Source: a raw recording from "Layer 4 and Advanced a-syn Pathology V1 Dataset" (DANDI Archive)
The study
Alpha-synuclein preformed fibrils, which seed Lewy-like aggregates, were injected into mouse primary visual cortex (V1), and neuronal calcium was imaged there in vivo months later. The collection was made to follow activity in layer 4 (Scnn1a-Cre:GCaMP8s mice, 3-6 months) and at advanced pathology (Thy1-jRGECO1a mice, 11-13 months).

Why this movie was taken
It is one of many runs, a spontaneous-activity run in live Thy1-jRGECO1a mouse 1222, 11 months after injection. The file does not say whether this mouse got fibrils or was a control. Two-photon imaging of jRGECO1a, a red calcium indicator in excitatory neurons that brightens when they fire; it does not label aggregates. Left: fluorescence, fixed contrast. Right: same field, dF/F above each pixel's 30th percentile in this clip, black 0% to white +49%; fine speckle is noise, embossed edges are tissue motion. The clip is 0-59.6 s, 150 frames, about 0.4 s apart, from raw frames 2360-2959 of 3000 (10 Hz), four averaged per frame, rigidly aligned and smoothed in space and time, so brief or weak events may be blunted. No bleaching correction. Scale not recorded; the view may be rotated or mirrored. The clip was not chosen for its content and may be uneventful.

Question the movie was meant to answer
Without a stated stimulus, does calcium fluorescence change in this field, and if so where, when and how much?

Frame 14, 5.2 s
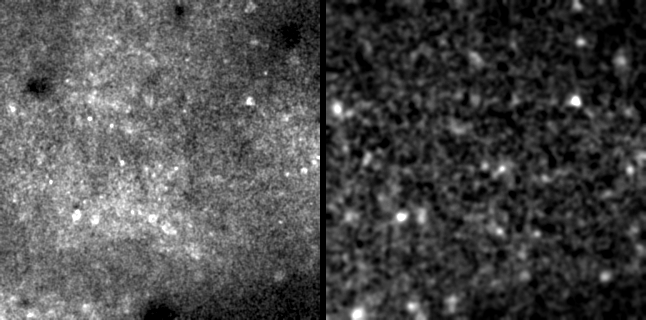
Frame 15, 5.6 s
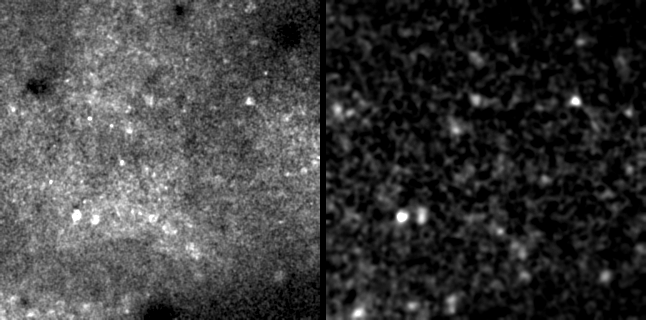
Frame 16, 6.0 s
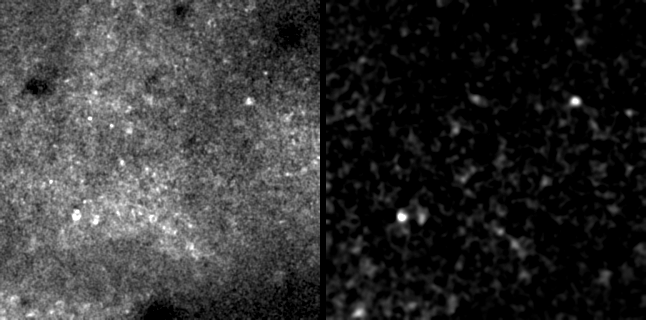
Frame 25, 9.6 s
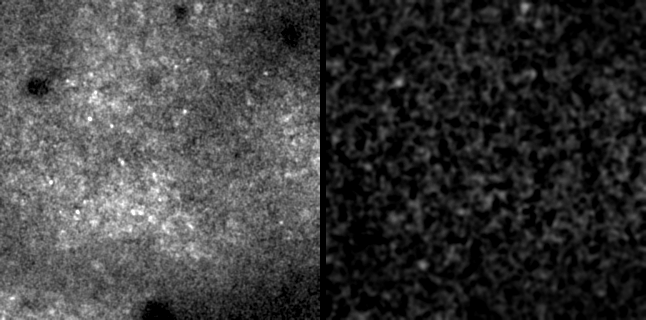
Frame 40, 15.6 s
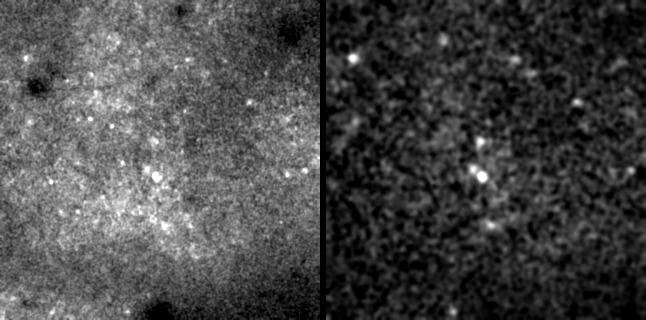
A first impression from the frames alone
A persistently active body changes partner after both large events, with the same delay. In the frames, one body (A) is bright with a neighbour beside it (B) at 5.2-6.0 s. At 8.4 s A is bright again, but now with a different neighbour (C) placed diagonally above B's side. After the second event the same exchange recurs: A with B at 17.2-17.6 s, then A with C at 20.4 and 22.0 s. Taking 5.6 and 17.6 s as the A+B frames, the delay to A+C is about 2.8 s both times. At 23.6 s a fourth neighbour on the opposite side is strong while A is low. At 56.0 s, after a small lift, A and B light again, but C is not seen at 57.6 s. The notes treat these as a lower pair and its second burst and do not say that the partner changes. Inference: this could be a local microcircuit replaying an ordered A+B then A+C pattern after strong drive, or successive compartments of one arbor. Two repeats are few.

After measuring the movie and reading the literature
Neighbouring neurons fire in similar order twice
After both of the two largest spontaneous surges in one minute of mouse visual cortex, one neuron lit with a neighbour and then with another about 2.8 seconds later, but the exchange was not clean, did not follow a third joint firing, and is too little evidence for a replayed circuit pattern.

The decisive test, aligning full-rate traces to every event in the 3000-frame run, could not be run here. What follows rests on two large events in one minute from one mouse.

The first reader saw a bright body, A, lit with neighbour B after each of the two large field-wide events and then, about 2.8 s later, with neighbour C. That core is real in 2 of 2 events: B peaks at 5.6 and 17.6 s, C at 8.4 and 20.4 s, several times above trace noise. C is a body of its own. Its centroid is the same both times, in-plane shift never exceeds 0.40 px, it looks like a ring-shaped soma, it stays near baseline in the first part of A's second plateau, and only one of 139 steady bright spots, A itself, brightens as C does, so a focus change is unlikely.

"Changes partner" claims more than the traces do. After the second event A stays bright through C's first peak, and B fires again between C's two peaks. In the first event the B signal contains a second patch that is absent later. Peak delays agree within the 0.4 s frame step, but half-rise delays are 1.8 and 2.6 s. When A and B fire together a third time, after a smaller lift, C does not follow. D fires after the second event only.

I then asked whether cells anywhere in the field keep their late timing. Four of 113 do, C and three distant ones, against 0.67 expected (p = 0.003). But the count drops to one (p about 0.36) when the peak threshold is raised from 0.20 to 0.25 or 0.30, the related correlation test rests on five cells and disappears after whole-clip motion and global regression, and none of 138 event pairs in four other movies shows it. The cluster was also picked because it repeated. This is a hint, not a finding.

The best reading is a separate neuron that fired late after both large events through shared state or by chance. Local replay is possible but disfavoured; one arbor is unlikely. The cause is untested. Averaging and smoothing limit timing but cannot create C, and this indicator line's published half-decay of 110-180 ms is far shorter than the delay.

The dataset record does not discuss this and no paper was found. Recurring spontaneous ensembles and short sequences in mouse V1 are already published (PMC8376248); what is left is a two-event example. Nothing ties it to alpha-synuclein, because the mouse's treatment is unstated.

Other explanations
1. Local A+B then A+C microcircuit replay: about 10%. For: order and peak delay recur in 2 of 2 large events. Against: B re-fires between C peaks, B is a different composite in event 1, half-rise delays are 1.8 and 2.6 s, and C is absent after the third A+B firing.

2. Successive compartments of one arbor: about 3%. Against: ring-like C, soma-sized round A and B, C near baseline in the first part of A's plateau. No z-stack, so not excluded.

3. C is A or B displaced by tissue shift: below 2%. Shift at most 0.40 px with a positive control; A, B and C are seen together at frames 53-55.

4. Axial motion or focus change: about 3%. For: vertical shift moves to -0.3 to -0.4 px after both events; motion plus global regressors explain 34% of C's variance, and no quiet frame shares that shift; a punctum at (85,201) rises with C (about 0.25-0.30), though it abuts C's ring; spot changes correlate 0.30 between the two windows. Against: only 1 of 139 steady spots, A itself, follows C's pattern.

5. Display or averaging artefact: about 2%. Four-frame averaging and 1-2-1 smoothing limit timing to about 0.4 s, so '2.8 s both times' means equal within roughly that step; sub-second order inside A+B cannot be read. Saturation (A 88%, B 80% of pixels at most) clips peaks and blurs A and B peak times; C reaches 14%. None creates a second body seconds later. The 60 s excerpt is what limits the count to two events.

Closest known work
Nearest opened: PMC8376248 (passages). Mouse V1 layer 2/3 two-photon imaging: spontaneous ensembles recur within and across sessions above shuffled data, and a supplement figure shows seqNMF temporal sequences in windows of about 1 s, including spontaneous activity. Same: recurring ordered spontaneous V1 activity. Differs: many events and animals, GCaMP6, shorter windows, no account of one cell swapping neighbours. Left as new: only a 2-event, seconds-long example in one clip. It cites Carrillo-Reid 2015b and Miller 2014, not opened.

PMC8643497 (passages): fibril-seeded mice at 9 months, somatosensory cortex, awake; raised spontaneous activity, and higher pairwise correlation during whisking but not stationary epochs. Same: fibril study, movement-linked coactivity. Differs: striatal injection, no sequences in the passages read; whether mouse 1222 got fibrils is unknown.

PMC6181368 (passages): Thy1-jRGECO1a lines, half-decay 110-180 ms; kinetics only.

PMC11971321 (abstract opening only): trained cortical slices replay temporal patterns; ex vivo.

PMC3689151 (abstract opening only): repeating spike sequences in hippocampal CA3 ex vivo, millisecond precision.

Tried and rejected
- First motion script failed (unsupported argument); replaced by direct cross-correlation with a positive control.
- Population-correlation repeat test looked strong but was poorly calibrated (7% of random pairs at p <= 0.01) and fragile.
- The peak-delay count was better calibrated but proved threshold-dependent, so I do not build on it.
- Frames outside the events with the shift seen during C's activity: none; replaced by the steady-spot focus control.
- A check output for other3 was cut off; rerun in a check.
- Not possible: unaveraged 10 Hz traces over 3000 frames; z-stack; behaviour; linking to fibrils (treatment not stated). Not attempted: registering the other mouse-1222 fields to this one.

